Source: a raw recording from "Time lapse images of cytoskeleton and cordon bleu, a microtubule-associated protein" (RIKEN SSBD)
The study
The authors ask how microtubules affect condensate formation and actin assembly by the actin nucleator Cobl (cordon-bleu) at epithelial junctions, using cell recordings and assays with purified proteins.

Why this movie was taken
It is a control without Cobl or microtubules, for comparison with movies containing full-length Cobl or its WH2-containing D5 fragment, with or without taxol-stabilized microtubules. No cells are present. Rabbit skeletal muscle actin (1 µM, 20% Alexa Fluor 488-labelled; grey) was mixed as monomers into polymerization buffer with 0.5% methylcellulose at room temperature, on glass coated with inactivated (NEM) myosin to tether filaments. Concentrations come from the general protocol. TIRF shows only fluorescence close to the glass. Single panel, 91 frames, 10 s apart, 0 to 15 min; the delay from mixing to the first frame is unknown. 0.16 µm per pixel, field 82 µm; no printed clock or scale bar. The file appears already background-subtracted (inferred) and is lightly smoothed, with one fixed contrast and no bleach or drift correction; brightness is not comparable with other movies.

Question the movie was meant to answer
What does actin alone do near the glass over this period, and when and where does it change, if at all?

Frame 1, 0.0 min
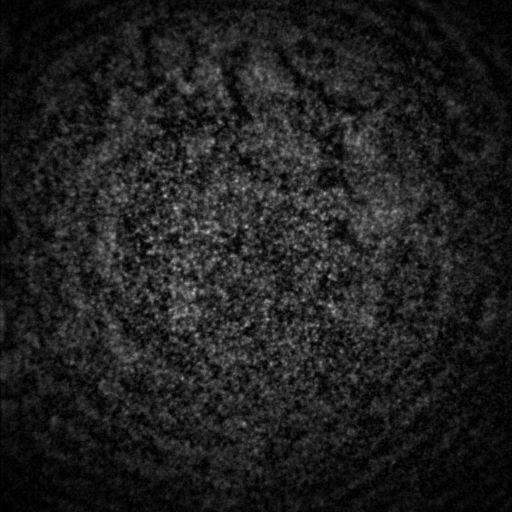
The system is purified muscle actin, which assembles without any help from a cell. In the polymerization buffer, ATP-actin monomers can join into two-stranded filaments, but the first dimers and trimers fall apart so readily that spontaneous nucleation is slow and rate-limiting. Once a nucleus survives, growth is easy: from published rate constants, a barbed end in 1 µM actin should add roughly 10 subunits per second, or 1.5 to 2 µm per minute, while the pointed end grows much more slowly. NEM-myosin grips filaments without walking along them, and methylcellulose crowds them toward the glass, where TIRF can detect them. With no Cobl to bring monomers together through its WH2 domains, and no microtubules, the movie probes how often actin nucleates by itself.

At this moment I see no resolvable filaments. Labelled actin gives only a weak, grainy signal without lines or persistent-looking ends, as expected if it is mostly monomers or oligomers too short to resolve. The brighter specks could be actin adsorbed to the glass, tiny seeds or noise; one frame cannot separate these. The broad patches and dark streaks probably reflect uneven illumination or background subtraction rather than actin organization. Polymerization may already have begun, since the delay after mixing is unknown.

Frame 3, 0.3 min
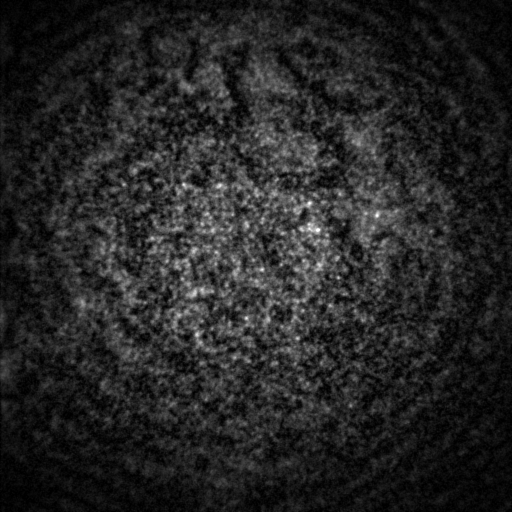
Actin has still not built filaments that I can resolve, although its signal near the glass is slightly stronger and coarser-grained in the centre than 20 s ago. More actin, perhaps as short oligomers, may be collecting within TIRF range, but three frames cannot separate that from a focus shift or noise.

The brightest specks do not behave like tethered, growing seeds: those that stand out at 10 s are not clearly the same ones at 20 s, and none lengthens into a line. They could be small oligomers passing through or briefly touching the surface, or just noise.

The lack of lines does not rule out nucleation. At the growth rate expected for 1 µM actin, a filament nucleated at the first frame would now be only about 0.5 to 0.7 µm long, a few times the pixel size and barely beyond a diffraction-limited spot. A real filament should stay put and elongate over the next minute.

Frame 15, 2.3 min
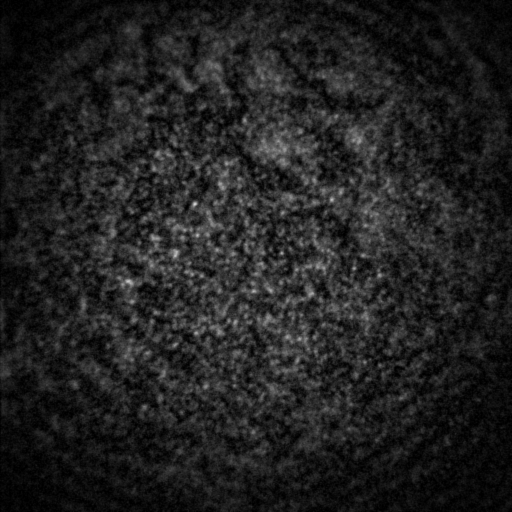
Actin has probably produced its first resolvable filaments near the glass, but only as isolated, faint cases. A slightly curved line about 4 to 5 µm long, just below the centre of the field, emerges from the grain at about 0.7 to 1.0 min. It keeps its place and orientation through 2.0 min and is fading now. Near the left side, a compact spot is fixed from about 0.5 min and stays near 2 µm long. That persistence fits actin held by NEM-myosin better than passing oligomers or noise, although a labelled surface feature is possible.

At the expected 1.5 to 2 µm per minute, the central line's length takes roughly two to three minutes to grow. If it is a filament, it probably nucleated earlier, perhaps in solution, and was then caught at the surface. I cannot measure elongation, because its ends fade into the grain. A second short line, left of centre at 2.3 min, needs later frames to confirm it.

The central signal has dimmed, so the early brightening was not the start of steady actin accumulation; bleaching or focus could contribute. The scarcity of filaments still fits slow spontaneous nucleation.

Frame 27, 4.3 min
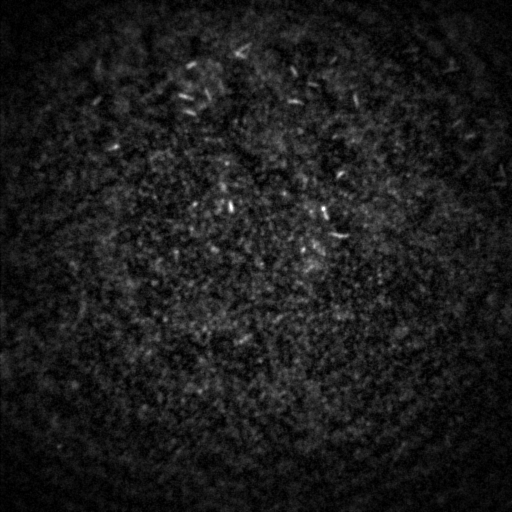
Actin has now moved from isolated candidates to clear filament assembly. The first sharp, short rods appear near the glass at about 2.5 to 3.0 min, and by 4.3 min there are twenty to twenty-five, mostly 2 to 3 µm long. They are straight, as expected for filaments much shorter than actin's known persistence length of about 10 µm. At 1.5 to 2 µm per minute they need at least one to two minutes of growth, and some may have grown in solution before methylcellulose pressed them down.

Many filaments are held loosely: those right of centre shift and turn between frames, so I cannot track their elongation securely. One in the upper left stays put from 3.7 min, probably gripped by NEM-myosin, and remains near 2 µm, although growth at the expected rate would have added about 1 µm. Two that touch in a T at 4.0 min appear separate later, suggesting contact rather than branching.

Filaments favour the upper half, perhaps because tethering or TIRF depth is uneven. The faint central line has sunk back into the grain and the short line left of centre is gone by about 3.3 min, while the fixed streak near the left side reaches just over 3 µm by 2.7 min and then dims and shortens. If these were filaments, bleaching or loss from the TIRF layer removed them; none became a rod.

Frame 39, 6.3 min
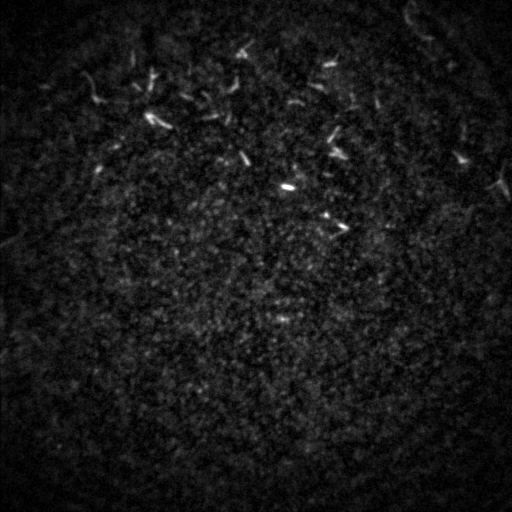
Actin keeps assembling, but filaments accumulate near the glass while individual ones hardly lengthen: about thirty are now visible, slightly more than at 4.3 min. An arched filament near the top of the field stays in place at 2.3 to 2.5 µm. A rod in the upper left keeps a length of about 2.6 µm from 4.7 to 5.8 min, then measures 4 µm ten seconds later and stays there to 6.2 min. That step is far too fast for monomer addition, so a second filament probably lay against its end. Neither approaches 1.5 to 2 µm per minute, which is also the rate reported for barbed ends on NEM-myosin [PMC4375888]. Pauses at the growing end, blocked ends or ends beyond TIRF range could explain this.

Much of the gain is probably capture from solution. Bright rods appear already 2 to 3 µm long, and one in the lower left is present at 6.0 min and gone by 6.3. Longer curved filaments, about 8 to 9 µm, now show thermal bending at the upper edges. V and triangle contacts right of centre keep rearranging, which favours crossing over branching. The lower half remains nearly empty.

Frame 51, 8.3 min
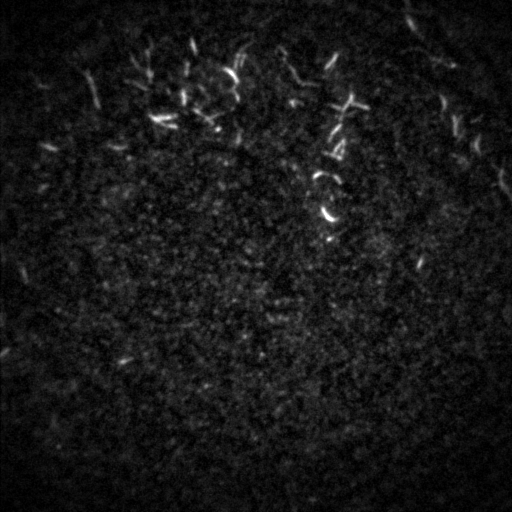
Actin filaments keep collecting near the glass, now roughly forty against about thirty at 6.3 min, still with little measurable lengthening of those already there. In the upper left, a paired V stays put from 6.7 min with arms near 4 µm, gaining nothing I can measure in over 1.5 minutes. This again suggests that much of the increase is capture of filaments grown in solution, although hidden or blocked ends cannot be excluded.

Attachment decides which filaments stay. A bright central rod is missing at 6.5 min, reappears at the same place as a compact spot at 6.7 min, and is gone from 6.8 min. That return favours a filament tilting on its tether before release over depolymerization. A rod of 2 to 3 µm right of centre remains from 7.2 min but swings, as if held at one point.

The column right of centre fills in rather than spreading: its whole length already held short filaments by 5.0 min, and new ones now arrive, touch and bend there. A bright 3 µm rod at its lower end at 7.7 min gives way to a bright arc about 2 µm away by 8.0 min, so the filament either moved and bent or was replaced. The persistent V need not be a branch, since no branching factor was added. Below the midline, visits remain sparse and mostly brief.

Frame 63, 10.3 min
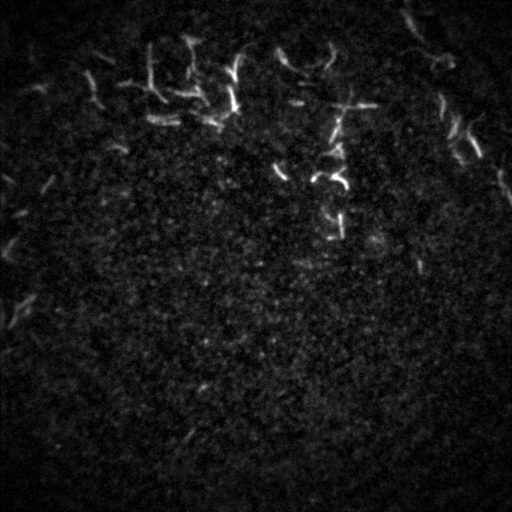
Actin filaments near the glass have become longer and more connected-looking, while their number rises only modestly, from roughly forty to somewhere between forty and fifty; the summed visible length grows by about a quarter, from 110 to 140 µm. In the upper left, rods that were separate at 8.3 min now touch end to side, and some continuous-looking lines reach 8 to 10 µm. Some growth is likely, but overlaps or end-to-end contacts could produce the same lines.

Isolated filaments still argue for capture with slow growth. A bright rod left of the column first appears at 9.3 min already about 3 µm long and gains nothing by 9.8 min. Within the next ten seconds it vanishes, and a thinner filament of 2 to 3 µm lies just above its place, curving slightly by 10.3 min. This looks like exchange between neighbouring filaments, or a sudden slide, rather than growth or depolymerization. At the column's lower end, a filament about 4 µm long pivots upright, so it is probably loosely held.

The upper-left V opens and closes to near-parallel, which favours two movable filaments over a rigid branch. Below the midline, filaments gather mainly along the left edge.

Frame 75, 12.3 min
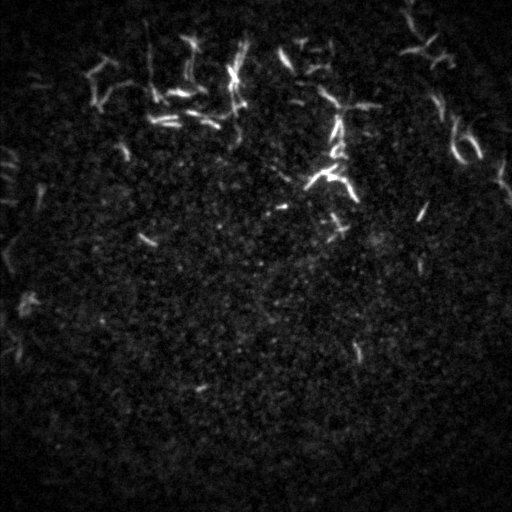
Captured actin filaments now combine into longer assemblies, with a few hints of real growth; the total is about fifty, only slightly more than before. The column's lower end shows how: two short arcs join into a bright chevron by 11.3 min, then hold nearly the same shape from 11.7 min, with arms near 6 µm. The sudden brightening fits arriving filaments lying along others; methylcellulose above about 0.2 to 0.3% is known to bundle concentrated actin solutions [PMC2443286]. The right arm's tip also advances 2 to 3 µm over the interval, so some elongation may contribute.

In the upper left, a vertical filament keeps its upper tip fixed until 11.5 min; a faint segment about 2 µm long then appears beyond it within ten seconds and reaches a little farther by 12.3 min. That first step is too fast for a barbed end, so a loose neighbouring filament entering TIRF range is likelier than elongation.

Contacts remain reversible: a filament joins the rod left of the column at 10.5 min, is gone by 11.2 min, and the rod then fades. Below the midline, a few filaments now persist, including one seen from 10.8 min, so capture there is no longer only brief.

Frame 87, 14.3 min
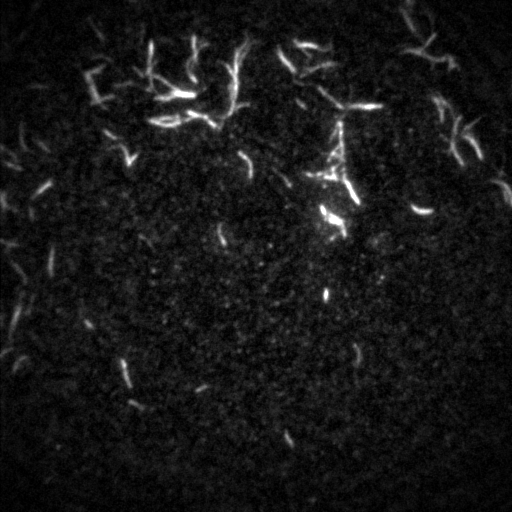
Actin filaments keep reaching the glass, about sixty now against fifty at 12.3 min, and more of the new arrivals settle below the midline and along the left edge, so the surface there can hold filaments after all. Arrival still outpaces elongation: a rod left of the column appears at 13.3 min already about 4.5 µm long, then bends without measurable growth in a minute. Below the midline, the filament present since 10.8 min also stays near 3.5 to 4 µm. Its signal has fallen by roughly half since then, which bleaching of a stationary filament would produce; hidden or dimmed ends could therefore mask some growth.

The assemblies remain dynamic. Beneath the column, a faint cross brightens by 13.0 min as filaments probably gather there, then rearranges from a triangle through two near-parallel rods into a compact bar. The chevron's left arm fades and breaks up while its right arm stays, which suggests loose bundling with uneven tethering.

The faint segment above the upper-left vertical filament comes and goes until 13.8 min and is missing at 14.0 min, which supports a loose, overlapping filament rather than a growing end.

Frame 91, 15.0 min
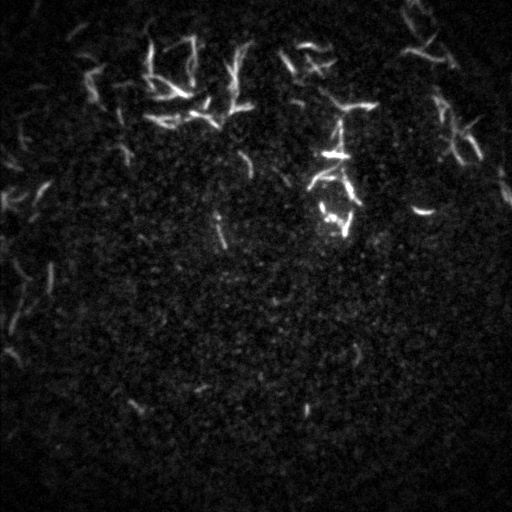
Actin filaments are still exchanging between solution and the glass, but over these last 40 seconds losses roughly match arrivals, leaving about fifty to sixty. A bar about 4 µm long appears across the column between 14.8 and 15.0 min, and a similar rod joins the cluster beneath. The chevron's left arm, broken up at 14.3 min, is again a clear arm from 14.5 min, so filaments reoccupy it or swing back into place. Growth at the expected rate would add only about 0.3 µm in 10 seconds, so the bar and rod were captured already formed or moved in from nearby.

Below the midline, a 5 µm filament and two shorter ones vanish by 14.5 min, and another by 14.8, while a new short one arrives at 15.0. Detachment or movement beyond TIRF range is likelier than depolymerization that fast. Holding there is uneven rather than absent: at least three other filaments stay, including the one present since 10.8 min, still without clear growth.

Overall, actin alone produced clear filaments only from about 2.5 to 3 min, then a sparse, uneven and rearranging population, mostly in the upper half. Surface capture shapes these counts, so they do not directly measure nucleation.

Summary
Purified actin assembles without a cell, Cobl or microtubules, limited at first by unstable nuclei. NEM-myosin holds filaments that reach the glass, and methylcellulose crowds them there. Before about 2.5 min I could resolve only a few faint, fixed features, chiefly a line of 4 to 5 µm from about 0.7 to 2.7 min and a streak near the left side; they were probably filaments, but they faded without becoming rods. Sharp rods, mostly 2 to 3 µm long, then accumulated from about 2.5 to 3 min: just over twenty by 4.3 min, about thirty by 6.3, forty by 8.3 and fifty by 12.3. They peaked near sixty at 14.3 min, and fifty to sixty remained at 15.0.

Capture of filaments formed elsewhere probably drove much of this rise: newly seen filaments that stayed had a median length near 3 µm and then hardly grew. Some elongation remains possible. From about 10 min, filaments in the upper half overlapped into longer, brighter assemblies, such as the chevron at 11.3 min. Contacts opened, pivoted and dissolved, favouring loose crossing or bundling over branching. In the last 40 s, losses roughly matched arrivals.

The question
The movie answers this partly. Near the glass, actin alone goes from no sharp filaments (0.0 and 2.3 min) to separate rods (from 2.5 to 3 min; 8.3 min frame), then to a sparse population that overlaps locally (12.3 and 15.0 min). Filaments gather along the upper part of the field, in the column right of centre and at both side edges; the centre and lower half stay nearly empty. That placement is not a property of actin itself: in the parallel actin-alone control, clear filaments also appear from about 3 min, but they spread through the centre and lower half and reach nearly twice the summed length. When and where filaments become visible is therefore clear. When and where they nucleate is not, because capture, release and TIRF depth shape the counts and the mixing delay is unknown. One control field also cannot show Cobl's effect.

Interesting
1. Filaments repeatedly occupy the same sites, especially the column and upper left, and these sites are on average darker than their surroundings in the first two minutes, in both controls. The surface may have sticky patches. Alternatively, subtracting a time-averaged background would darken places filaments occupy later and weaken immobile ones. Recurrence and early darkness are fairly sure, the cause unsure. Check the raw frames and image labelled NEM-myosin.

2. Filaments that can be followed in place for over a minute show a median length change near zero, although about 1.5 µm per minute is reported for barbed ends on NEM-myosin [PMC4375888]. Apparent gains of 1 to 2 µm, as at 6.0 and 11.7 min, came in single ten-second steps. Pauses, blocked barbed ends, depleted monomer or ends outside TIRF could explain this, and stationary filaments dim as if bleaching, which may hide their tips. I am fairly sure of the slow apparent growth, not of its cause. Add fresh actin in a second colour and vary tether density and light dose.

3. Short filaments bend sharply, such as the 3 µm arc at 8.0 to 8.3 min, and bright assemblies form without added crosslinkers. Several tethers could pin the bends, and crowding could bundle filaments: methylcellulose above about 0.2 to 0.3% bundles more concentrated actin [PMC2443286]. I am fairly sure of the bends, less of bundling here. Vary methylcellulose and NEM-myosin separately, and calibrate single-filament brightness.

